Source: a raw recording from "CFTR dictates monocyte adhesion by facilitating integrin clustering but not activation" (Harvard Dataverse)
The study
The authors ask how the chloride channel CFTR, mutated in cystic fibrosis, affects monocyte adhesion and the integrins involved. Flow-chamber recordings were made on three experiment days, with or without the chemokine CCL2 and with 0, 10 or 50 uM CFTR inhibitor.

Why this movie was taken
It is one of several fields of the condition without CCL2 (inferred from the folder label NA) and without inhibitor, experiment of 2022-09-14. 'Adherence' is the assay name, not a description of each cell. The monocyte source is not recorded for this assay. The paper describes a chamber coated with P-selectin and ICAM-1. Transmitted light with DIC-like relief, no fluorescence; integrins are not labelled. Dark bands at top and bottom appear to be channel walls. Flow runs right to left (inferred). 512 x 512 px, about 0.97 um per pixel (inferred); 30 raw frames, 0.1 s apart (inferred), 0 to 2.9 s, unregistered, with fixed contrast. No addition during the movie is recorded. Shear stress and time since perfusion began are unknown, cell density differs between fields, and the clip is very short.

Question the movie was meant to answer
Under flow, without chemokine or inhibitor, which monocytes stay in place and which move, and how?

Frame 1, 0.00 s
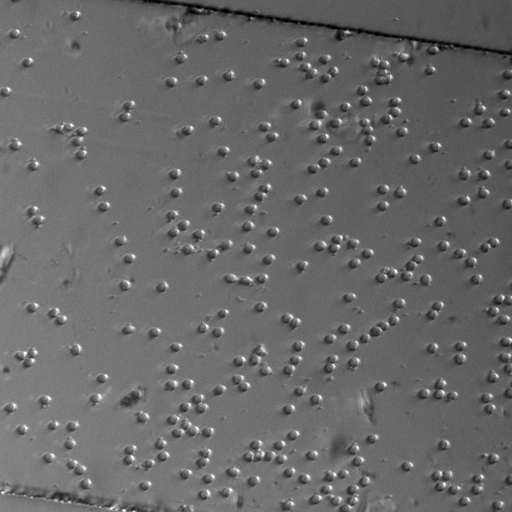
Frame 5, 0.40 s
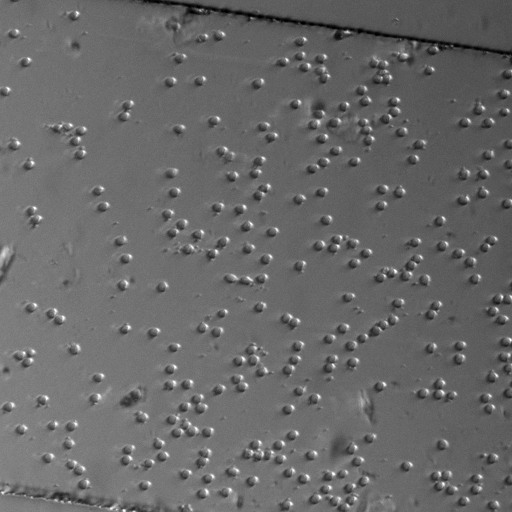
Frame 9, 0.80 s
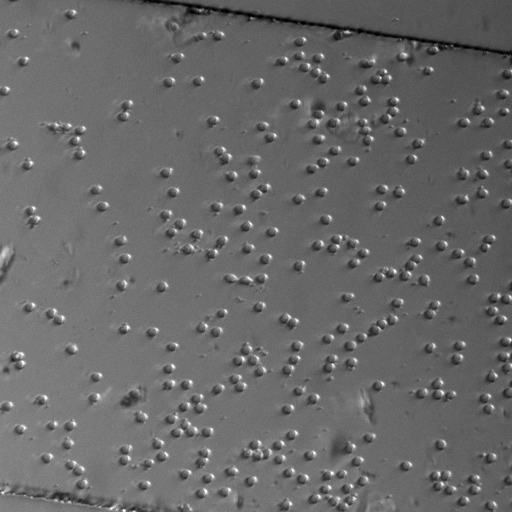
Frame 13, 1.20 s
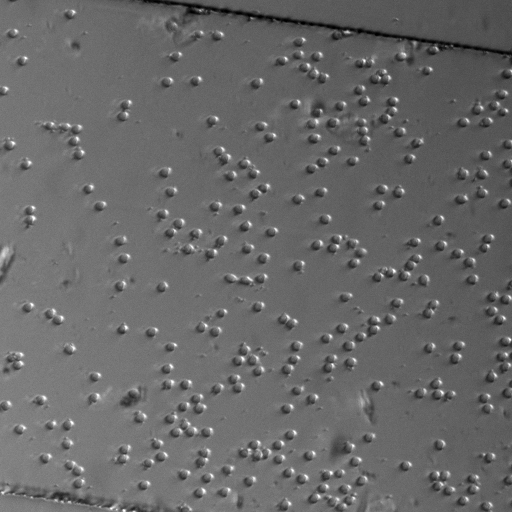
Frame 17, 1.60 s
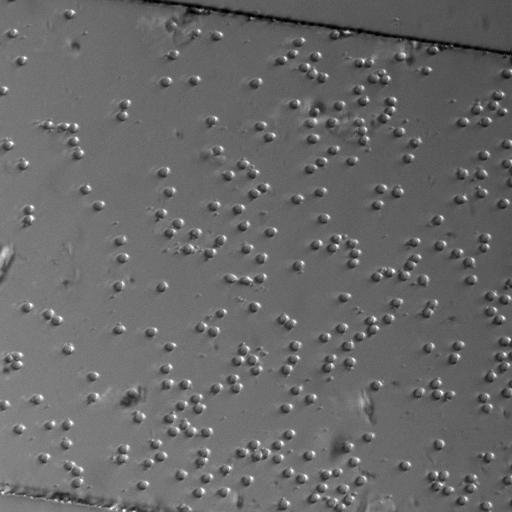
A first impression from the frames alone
Creep may be too slow and too uniform for rolling on a few selectin bonds; it resembles integrin-assisted slow rolling without chemokine. Frames: nearly all cells creep at about 1-4 µm/s (median about 2.4), while streaks taken to be free cells pass at about 1-2.5 mm/s, several hundred times faster. Slips stand out as rare events on a smooth background. Established: in neutrophils, selectin engagement can partly activate β2 integrins, and ICAM-1 then slows rolling. Inference: a few flickering selectin bonds should give stop-and-go motion in most cells. A narrow, very slow creep suggests many parallel bonds, or intermediate-affinity integrins already engaged without CCL2. This challenges the notes' 'few, short-lived bonds' reading, and would make the no-chemokine baseline a state in which CFTR could already act on integrins.

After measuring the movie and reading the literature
Rolling monocytes creep slowly but in jerks
Without chemokine nearly all tracked monocytes creep downstream at about 2 micrometres per second, most of them jerkily rather than smoothly, and neutrophils rolling on P-selectin with no integrin ligand have been reported at a similar speed, so the movie does not show that integrins are already engaged.

What cannot be tested comes first: no listed field lacks ICAM-1 or blocks beta2 integrin, and shear, coating density and sub-0.1 s motion are unknown. The movie therefore cannot identify the molecules holding the cells.

What is seen: 220 of 230 fully tracked monocytes move above 0.6 um/s, median 2.26 um/s. Stationary cells exclude drift. Three other chemokine-free fields, one with 50 uM inhibitor, agree at 1.96-2.10 um/s; with CCL2, 90 of 98 cells, or 118 of 160 with inhibitor, are still.

The motion is not smooth: 167 of 220 movers vary more than the 95th percentile of 90 arrested cells shifted at constant speed, and 112 of 220 burst above 5 um/s, against 1 of 90. 53 of 220 cannot be told from constant speed by this test. First and second track halves agree weakly (r = 0.32), so much of the spread is fluctuation within cells.

In the main field the cells appear to roll: 184 of 186 that moved at least 4 um lost internal texture beyond the control, with distance rather than time. This is narrower elsewhere: only 3 of 6 CCL2 field 1 movers did, counts in two fields depend on the reference, and some still cells lose texture too. Rotation was not tracked directly.

Several attachments failing in turn fits the rare pauses and the jumps. But simulated independent 0.2 um steps match the speed variation and pause share as well, failing only on burst frequency and on correlation beyond one frame. The reader's refuting case, many small jumps, remains open.

Slow speed does not imply integrin engagement. Published neutrophils roll at about 3.1 um/s on P-selectin alone and 1.2 um/s with ICAM-1; these cells fall between. Mouse neutrophils micro-jump on P-selectin when tethers break. Integrin-assisted slow rolling without chemokine is established there and may operate here, untested. One inhibitor field shows similar speed and somewhat fewer bursting cells (125 of 358 against 112/220, 136/304, 144/337); one field on one day settles nothing about CFTR.

Processing: these are raw single-plane frames without projection or registration. A 0.1 s exposure can smooth stops and raise lag-1 correlation, making motion look smoother, not jerkier. Keeping full-length tracks drops some fast cells (incomplete tracks: median 3.15 um/s, n = 17). A 2.9 s excerpt inflates spread between cells and cannot show slow changes. Absolute speeds rest on inferred scale and frame rate.

The source paper was unavailable. Conclusion: observation partly right, mechanism not supported, nothing beyond known leukocyte rolling shown.

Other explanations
1. Intermediate-affinity beta2 integrin on ICAM-1 slows the roll. For: known in neutrophils without chemokine and HL60. Against the inference: the speed lies between the published P-selectin-only and P-selectin/ICAM-1 values, and smoothness fails. Contributing about 0.5; shown here, no.
2. Few short-lived selectin bonds, many small discrete steps. For: 0.2 um simulated steps match CV and pauses. Against: simulated lag-2 correlation about -0.05 against 0.18 seen; simulated bursting cells 25% against 51%. Steps 0.4 um or larger give too many pauses (5.9% or more). About 0.15; stops shorter than 0.1 s are unresolved.
3. Sliding or crawling. Against in the main field: texture turnover 184/186. For a minority: 3 of 6 CCL2 field 1 movers keep texture. About 0.05 as the main mode here.
4. Drift, pulsation, tracking noise. Against: stationary cells, controls, main-field common mode at chance (0.0031 against 0.0045). For a small part elsewhere: NA field 6 0.0060 against 0.0030 and NA+50 0.0045 against 0.0028, still under 1% of variance; neighbours within 16 px correlate 0.04-0.07. About 0.01 as the cause.
5. CFTR acts on integrins at baseline. One inhibitor field, 1.99 against 1.96-2.26 um/s; bursting cells 125/358 against 112/220, 136/304, 144/337, a difference in a direction that could suit an effect but is n = 1 field. About 0.05.

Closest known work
Nearest: PMC5013657 (opened, passages): human neutrophils at 6 dyn/cm2 roll at about 3.1 um/s on P-selectin only, about 1.2 um/s on P-selectin/ICAM-1 without arrest, arresting when IL-8 is added; extended intermediate-affinity (E+H-) integrin clusters appear without chemokine. Same: substrate logic, chemokine-free slow rolling, chemokine arrest, similar speed. Differs: neutrophils, known shear, integrin reporters. Left as new: only a description of jerkiness in these monocytes; the mechanism is theirs.
PMC4928115 (opened, passages): mouse neutrophils on P-selectin, 5.2 um/s at 6-10 dyn/cm2, tether breaks give micro-jumps. Same: slow roll with jumps. Differs: tethers imaged, higher shear, neutrophils.
PMC10164934 (opened, passages): ICAM-1 lowers P-selectin rolling speed and lengthens stops in neutrophils and HL60. Same: question. Differs: low shear, cell type, 0.02 s steps.
PMC5349612 (opened, passages): rolling HL60 cells have patchy adhesion and v = r*omega when in traction. Same: rotation-translation coupling. Differs: individual rotation tracking over many turns.
PMC9692129 (opened, passages): P-selectin activates neutrophil beta2 integrins under flow; no monocyte rolling speed read.
PMC13685610 (opened, passages): same group's actin-cortex paper, background only.
PMC3656870 (not opened, abstract only): tethers anchored by VLA-4/VCAM-1 in THP-1 arrest; different ligand.

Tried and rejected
Drift, pulsation and neighbour coupling as the cause: rejected; apparent shifts of 'debris' and 'wall' patches in a check come from cells inside those patches. In the main field speed falls slightly towards the inlet side (r = -0.32 with x) and crowded cells are slower (2.18 against 2.65 um/s); neither repeats consistently (NA field 6: 1.98 crowded, 1.77 isolated), so no density claim. Global image stepper shows the tracker sees steps and pauses but shares its steps across cells; replaced by the per-cell simulation in a check. First control (9% bursts) contained real movers; restricted in a check to 90 truly arrested cells (1 of 90). First texture script returned nothing, probably a timeout; rerun. Automatic streak score was dominated by cells. Shear not estimated: streak heights unknown. Raw single-plane frames, no projection; possible excerpt effects are given in the report.

